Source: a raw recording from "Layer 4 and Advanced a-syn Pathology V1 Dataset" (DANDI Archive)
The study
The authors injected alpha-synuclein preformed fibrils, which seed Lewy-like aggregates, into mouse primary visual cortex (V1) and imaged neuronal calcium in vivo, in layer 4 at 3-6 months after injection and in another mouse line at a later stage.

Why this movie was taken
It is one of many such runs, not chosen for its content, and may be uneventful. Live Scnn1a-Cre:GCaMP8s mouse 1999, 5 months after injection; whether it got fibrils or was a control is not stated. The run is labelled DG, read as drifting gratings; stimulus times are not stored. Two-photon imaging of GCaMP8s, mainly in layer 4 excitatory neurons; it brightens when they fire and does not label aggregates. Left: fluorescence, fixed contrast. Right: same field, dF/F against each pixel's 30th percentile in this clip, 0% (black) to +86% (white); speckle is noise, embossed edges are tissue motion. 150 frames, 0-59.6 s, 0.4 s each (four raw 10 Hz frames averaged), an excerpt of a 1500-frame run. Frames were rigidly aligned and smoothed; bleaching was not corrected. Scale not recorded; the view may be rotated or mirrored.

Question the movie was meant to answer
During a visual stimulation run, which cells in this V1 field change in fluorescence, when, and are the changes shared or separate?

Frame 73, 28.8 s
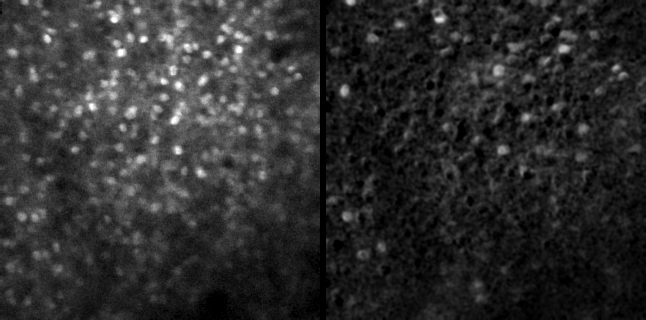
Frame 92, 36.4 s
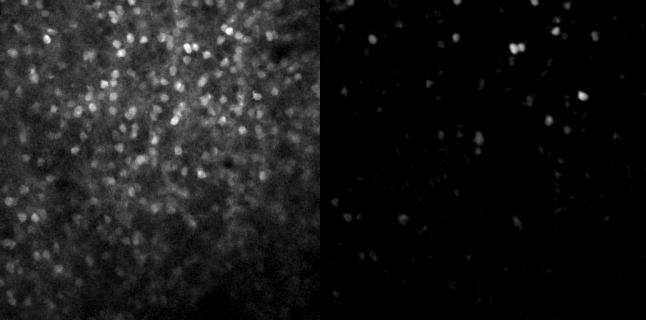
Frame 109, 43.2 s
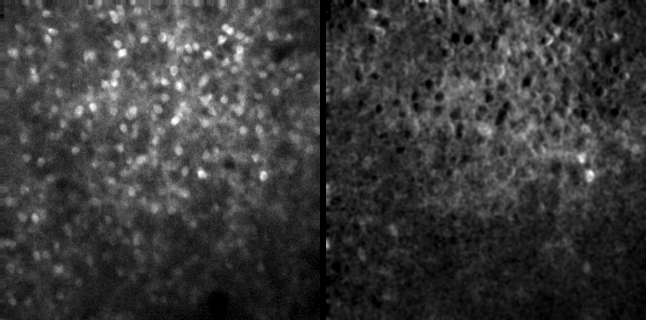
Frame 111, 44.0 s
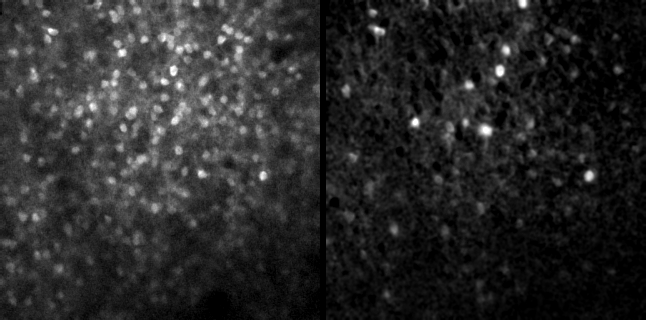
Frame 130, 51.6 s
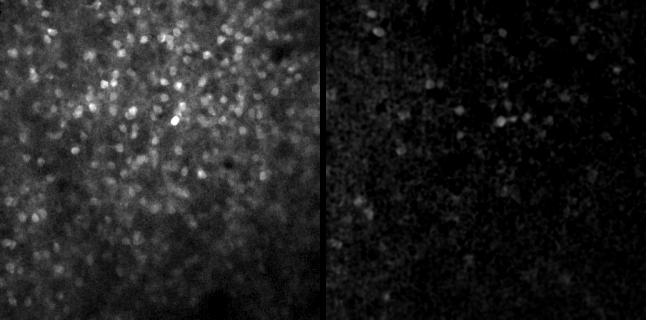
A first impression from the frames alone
One layer 4 neuron fires in three bouts about 15 s apart, each beside a shared surge. Seen: a soma at the same tissue position is bright at 28.8-30.4 s, again at 44.0-45.6 s and again at 59.2-59.6 s. I see no comparable signal from it in the other displayed frames. The notes treat these as separate events; matched by position they are one cell. Noted peaks are about 29.6, 44.0 and 58.8 s, so both gaps are close to 14.5 s, and each bout accompanies a mesh surge (29.2, 43.2, 58.8 s). Inference: a repeated stimulus or a recurring network event could recruit this cell. This is the nearest thing to a repeatable response in the clip. Limits: only three bouts, no matching bout from this cell near 14 s, and many mesh surges do not recruit it.

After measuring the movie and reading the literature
Three evenly spaced bouts off the field's beat
One visual-cortex neuron really does flash three times about 14.7 seconds apart, but many cells in the same view share a 4-second beat, possibly the visual stimulus, that its flashes do not follow, so the even spacing is most likely chance, although three flashes cannot prove it.

First, what could not be tested: stimulus times are not stored and only 600 of the 1500 raw frames are here, so neither grating alignment nor later bouts could be checked.

The observation holds for one cell and three of three bouts. The same oval soma, with the same neighbours, lights up each time, rising from about 100 to 356, 337 and 342 raw units above neuropil, with at most half a pixel of residual motion. Half-rise times give two intervals of 14.7 s, good to about one 0.4 s frame. Four-frame averaging limits that precision, and the excerpt cuts the third bout, but neither averaging nor the baseline display can create such bouts: they are in the fluorescence panel.

The link to surges carries no weight: 79% of frames lie within two frames of one of 27 surges, so three coincidences have even odds.

The useful test was whether the field has its own clock. In this movie 77 of 280 cells carry a 4.0 s rhythm, whose phase persists between clip halves (0.81) with or without neuropil subtraction (0.94 raw, 0.84 with the field signal removed). Six of ten cells with at least three bouts fire at a nearly fixed phase of it, against 0.7 expected. The weak rhythm is present in six of six movies from four mice, though bouts lock clearly in only two by cell count, and residual motion also has some 4 s power. A grating cycle is the likely source, but untested.

The target does not follow it. Bouts begin at phases 0.74, 3.46 and 2.15 s; intervals are 3.7 cycles. It is the least locked of the ten, one of four below 0.4. Three events cannot prove independence, since 38% of random triples score below 0.4.

A network event has weak support. Bout patterns are mildly similar (0.13-0.33); one other cell barely joins all three bouts, where overlap predicts about one, and another joins two.

Equal spacing to 0.8 s has a 23% chance of arising in at least one of the seven three-bout cells here; three of 30 across six movies showed it (P 0.12), with different intervals.

I therefore read this as ordinary sparse, variable firing whose spacing looked regular. The nearest paper opened, PMC5519560, reports somata less reliable than coherent neuropil in mouse V1, in layer 2/3. Only the spacing would be new, and it is not established. No source paper was found.

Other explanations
1) A repeated stimulus drives the cell (first reader): about 10%. Against: 14.7 s is not a multiple of 4.0 s; the three onsets need an arc of about 2.6 s of the 4 s cycle, too broad for one stimulus at fixed latency. For: the schedule is unknown; different stimuli with different latencies, or a second schedule, are not excluded. 2) Recurring network event or tiny ensemble: about 10%. For: bout pattern correlations, target excluded, 0.33, 0.20 and 0.13 (97th, 90th, 86th percentiles of same-lag pairs); two cells including the target rise in all three windows (random triples P 0.016, biased because the target chose the windows); a second cell (161,192) has bouts at 29.0, 44.2 and 54.5 s, so it joins 2 of 3 bouts. Against: 42-45 cells rise in each window, independent overlap predicts 1.1, the other all-three cell (122,127) is at 3.1-3.2 MAD in two of them. 3) Intrinsic or behavioural ~15 s rhythm: about 4%; no behaviour is recorded, nothing comparable at 14 s. 4) Motion, focus, neuropil bleed-through, different cells or repeated frames: about 1%.

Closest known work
Nearest opened: PMC5519560 (passages): two-photon mouse V1 with moving gratings; neuropil responses more reliable than neighbouring somata, stimulus-independent neuropil fluctuations coherent over 200 um. Same: shared mesh with loosely coupled somata. Differs: layer 2/3, no evenly spaced single-cell bouts. PMC4040453 (passages): variable grating responses in mouse V1. Differs: trial-aligned. PMC6458908 (passages): mouse prefrontal neurons with 1/f spectra and timescale-dependent population coupling. Differs: spikes, other area. PMC8643497 (passages): fibril-seeded mice, layer 2/3 somatosensory cortex, raised spontaneous activity and synchrony. Differs: area, layer; our mouse's group is unknown. PMC6971207 (passages): layer 4 Scnn1a imaging with phase-reversing gratings. PMC8376248 (search abstract only): stable and transient ensembles. Left as new: only the 14.7 s spacing in one cell, which is not established.

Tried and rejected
Different cells at the three times: rejected. Motion or neuropil artefact: rejected for the bouts. Results against using 4 s as a clock: summed population onsets exceeded the shuffle null at 4 s in 1 of 6 movies; pooled large bouts are phase-locked in 2 of 6 (this movie, rec_16238951; others P 0.11-0.65); cells with resultant of 0.9 or more exceed chance in 2 of 6 (this movie 6 of 10; rec_16239363 6 of 14). Split-half values at other periods run from -0.49 to 0.22, and for raw somata from -0.82 to 0.82; raw rec_16239394 gives 0.82 at 3 s against 0.63 at 4 s, falling to 0.15 against 0.71 once the field signal is regressed out. Residual vertical shift has 2-3 times neighbouring power at 4 s in four movies, this one included, so motion may add to the weak population rhythm, though not to large bouts. Same-cell matching in this mouse's other runs: field matched (0.63, 0.68 against 0.24), soma not. A check failed on a library argument, rerun as a check. My first draft gave the onset arc as 2.7 s; it is about 2.6 s.

